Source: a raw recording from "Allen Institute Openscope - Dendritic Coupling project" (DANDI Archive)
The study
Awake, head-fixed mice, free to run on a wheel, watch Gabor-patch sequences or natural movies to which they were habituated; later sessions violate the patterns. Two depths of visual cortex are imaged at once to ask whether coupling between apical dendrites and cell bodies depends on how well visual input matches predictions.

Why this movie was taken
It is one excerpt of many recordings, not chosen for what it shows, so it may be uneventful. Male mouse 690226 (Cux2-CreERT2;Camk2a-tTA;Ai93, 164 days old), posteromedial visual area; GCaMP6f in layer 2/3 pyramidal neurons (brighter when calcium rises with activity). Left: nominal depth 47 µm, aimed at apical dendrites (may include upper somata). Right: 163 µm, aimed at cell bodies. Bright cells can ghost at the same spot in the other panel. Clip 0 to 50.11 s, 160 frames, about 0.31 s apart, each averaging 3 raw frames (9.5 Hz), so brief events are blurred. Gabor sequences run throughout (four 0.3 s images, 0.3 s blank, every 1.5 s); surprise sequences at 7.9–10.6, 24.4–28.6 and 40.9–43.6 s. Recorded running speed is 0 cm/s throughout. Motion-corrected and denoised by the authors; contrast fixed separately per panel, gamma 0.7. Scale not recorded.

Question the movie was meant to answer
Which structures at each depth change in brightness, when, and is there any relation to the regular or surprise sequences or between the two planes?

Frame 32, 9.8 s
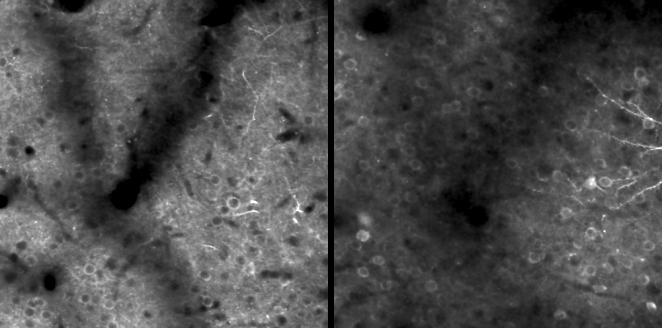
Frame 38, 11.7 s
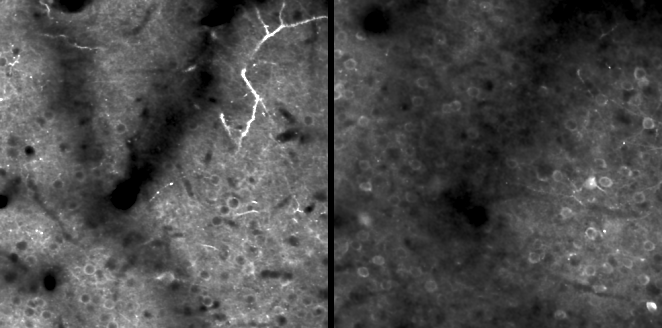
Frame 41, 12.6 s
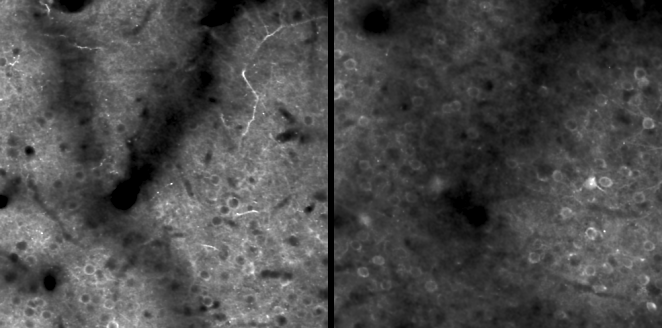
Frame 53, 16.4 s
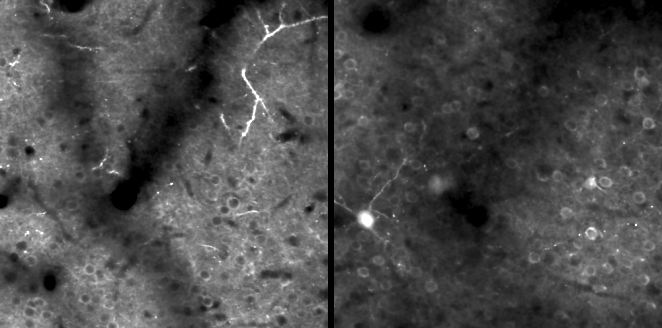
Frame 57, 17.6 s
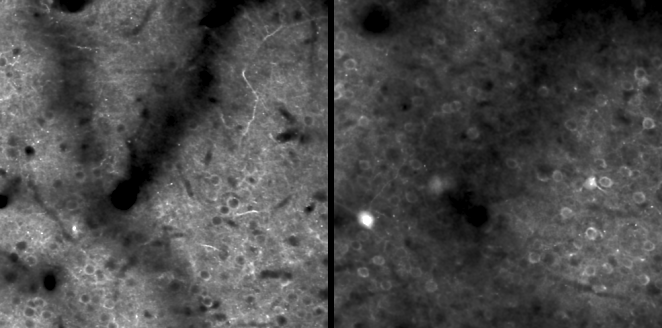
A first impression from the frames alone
A fragmented shallow arbor lights about 2 s into all three surprises, at a nearly constant phase of the 1.5 s sequence. Seen: the same disconnected pieces brighten together at about 9.8, 11.3, 26.5 (weaker), 30.9, 36.9-37.2 and 42.9 s. The notes describe these as unrelated flares. Arithmetic from the stated surprise onsets (7.9, 24.4, 40.9 s): 9.8, 26.5 and 42.9 s are 1.9, 2.1 and 2.0 s after onset. The 11.3 s event follows the 9.8 s event by one sequence period. On a 7.9 + 1.5n s grid, all six peaks fall roughly 0.4-0.6 s into a sequence. Inference: one neuron's tuft may be image-locked, with its probability or size raised by surprise. The summary reports no visible relation to surprise, so this unit is the main candidate exception. Caution: two events fall outside surprises and well away from them, the pattern was found post hoc, and frames are 0.31 s long.

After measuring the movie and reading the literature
One neuron's dendrites keep time with image sequence
Scattered bright fragments near the brain surface flash as one unit, and usually with branches about 0.1 mm deeper, so they probably belong to one nerve cell; in this 50-second clip all seven flashes came at the same moment of the repeating picture sequence, but this did not clearly repeat the day before and surprising pictures did not clearly make it fire more.

What went against the finding comes first. Surprise does not clearly raise this unit's activity: 3 of 7 events fall in surprise windows where 1.5 are expected (p 0.18), they are not larger, and the two largest lie outside. The sequence lock was significant in 1 of 2 sessions. The whole-session average that would settle both cannot be run on excerpts.

The fragments themselves are real and are one unit. The Y-shaped process, the segment under it and the stub beside the ring-shaped soma rise and fall together (r 0.93-0.97), in seven events rather than six.

They have a partner in the other plane: two thin branches that light at the same times (r 0.88; best circular shift 0.38), beside a blurred glow that follows more weakly. The same pixels in the shallow panel show nothing, so this is not bleed-through. Masks drawn here give r 0.89 on the previous day. Of ten events not used to draw the deep mask, ten rank in the top fifth of frames and five in the top twentieth, so the link is consistent but often weak. One layer 2/3 cell cut by both planes is the simplest reading; continuity, and the glow being its cell body, are inferred.

Timing is tight in this clip. All seven peaks fall 0.37-0.64 s into the 1.5 s sequence (R 0.94, p 0.0002, about 0.01 after correcting for 48 units), stable to leaving out any event, with R above 0.9 only at 1.50-1.51 s. An interval shuffle gives p 0.13, but it preserves the lock it tests. An early image may be the driver; this is untested.

Three equal latencies after surprise need only three second-sequence hits once a cell is locked: p 0.012, about 0.3 over 26 shallow units. If the fourth image is the violation, as in the sister study, the events precede it in their own sequence. The previous day gives 2 of 6 events in surprise, and R 0.56, p 0.15.

The deep-to-tuft ratio varies between events without evident relation to surprise. The weakest deep responses partly coincide with motion or focus drops, so little can be claimed.

Averaging three frames blurs timing by about 0.3 s and may offset the phase, but cannot create a 1.5 s rhythm in one unit only. Denoising by the authors may smooth events; clipping limits large peaks; a 50 s excerpt chosen before analysis still leaves a post hoc choice of unit.

The nearest paper opened, PMC10860604, did not record both compartments of the same neurons. What remains new is one example.

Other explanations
1. Surprise raises the response (first reader). FOR: 3 of 3 runs hit at 1.9-2.1 s; only 1 of 26 shallow units does so; amplitude-weighted p 0.09 the day before. AGAINST: rate p 0.18; surprise events are not larger (z 20, 12, 16 against 28, 21, 6, 24); given sequence locking, p 0.012 times 26 units is about 0.3; the day before 2 of 3 runs hit, 2 of 6 events, rate p 0.61. Likelihood 0.1.
2. Chance clustering of phase. FOR: 7 events, 48 units, no significant lock the day before, interval-shuffle p 0.13. AGAINST: p 0.0002 (about 0.01 corrected), period exactly 1.50 s, stable to leave-one-out. Likelihood 0.25.
3. Unrelated neurites firing together: r 0.93-0.97 on two days makes this unlikely (below 0.05).
4. Two neurons, tuft and deep branches, driven by the same image. FOR: continuity is not seen between planes; deep/tuft ratio varies. AGAINST: r 0.88 and 0.89 on two days, when phase lock was strong on only one. Likelihood 0.12.
5. Crosstalk: deep mask in left panel r -0.01 and 0.14. Below 0.03.
6. Motion or focus: some events coincide with drops in image similarity (for example shallow z -5.4 at frame 37), but frames 32 and 118 do not and the local ring is subtracted. It cannot explain the events, but can change their size.

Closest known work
Nearest: PMC10860604 (opened, passages): OpenScope A-B-C-D-G against A-B-C-U-G Gabor sequences, GCaMP6f, L2/3 and L5 somata or distal dendrites. Same: stimulus family, compartments, ROI-level preference. Differs: compartments not in the same neurons; population averages. It warns that single-ROI surprise indices can reflect receptive fields.
PMC6974354 (opened, passages): L5 V1; tuft branches r 0.92, high soma-tuft coupling independent of visual stimulation. Same: tuft-wide events coupled to lower compartments. Differs: layer 5, V1.
PMC10849505 (opened, passages): L2/3 V1 somata selective for single elements of a trained sequence, sparse, no significant substitution error. Differs: somata only, V1.
PMC9981605 and PMC10192216: not opened, abstracts only.
Left as new: a single instance of a probable L2/3 tuft and deep-dendrite pair in area PM, found again the next day, with sequence-timed firing in one clip.

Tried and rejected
A further branch at about (x 303-316, y 174-194) seemed part of the arbor (r 0.58-0.66), but is bright only in 1 of 7 events (11.3 s, z 20.7; 1.6 or less otherwise), so it was left out; another cell or selective recruitment cannot be told apart. Unit search in the other mouse found no shallow unit with 3 or more events, so there is no shallow control; one deep unit in rec_15984224 hit both surprise runs at one latency, so such coincidences occur. A tuft-only event was considered and dropped as confounded by motion. Not testable here: whole-session alignment to every surprise and image.

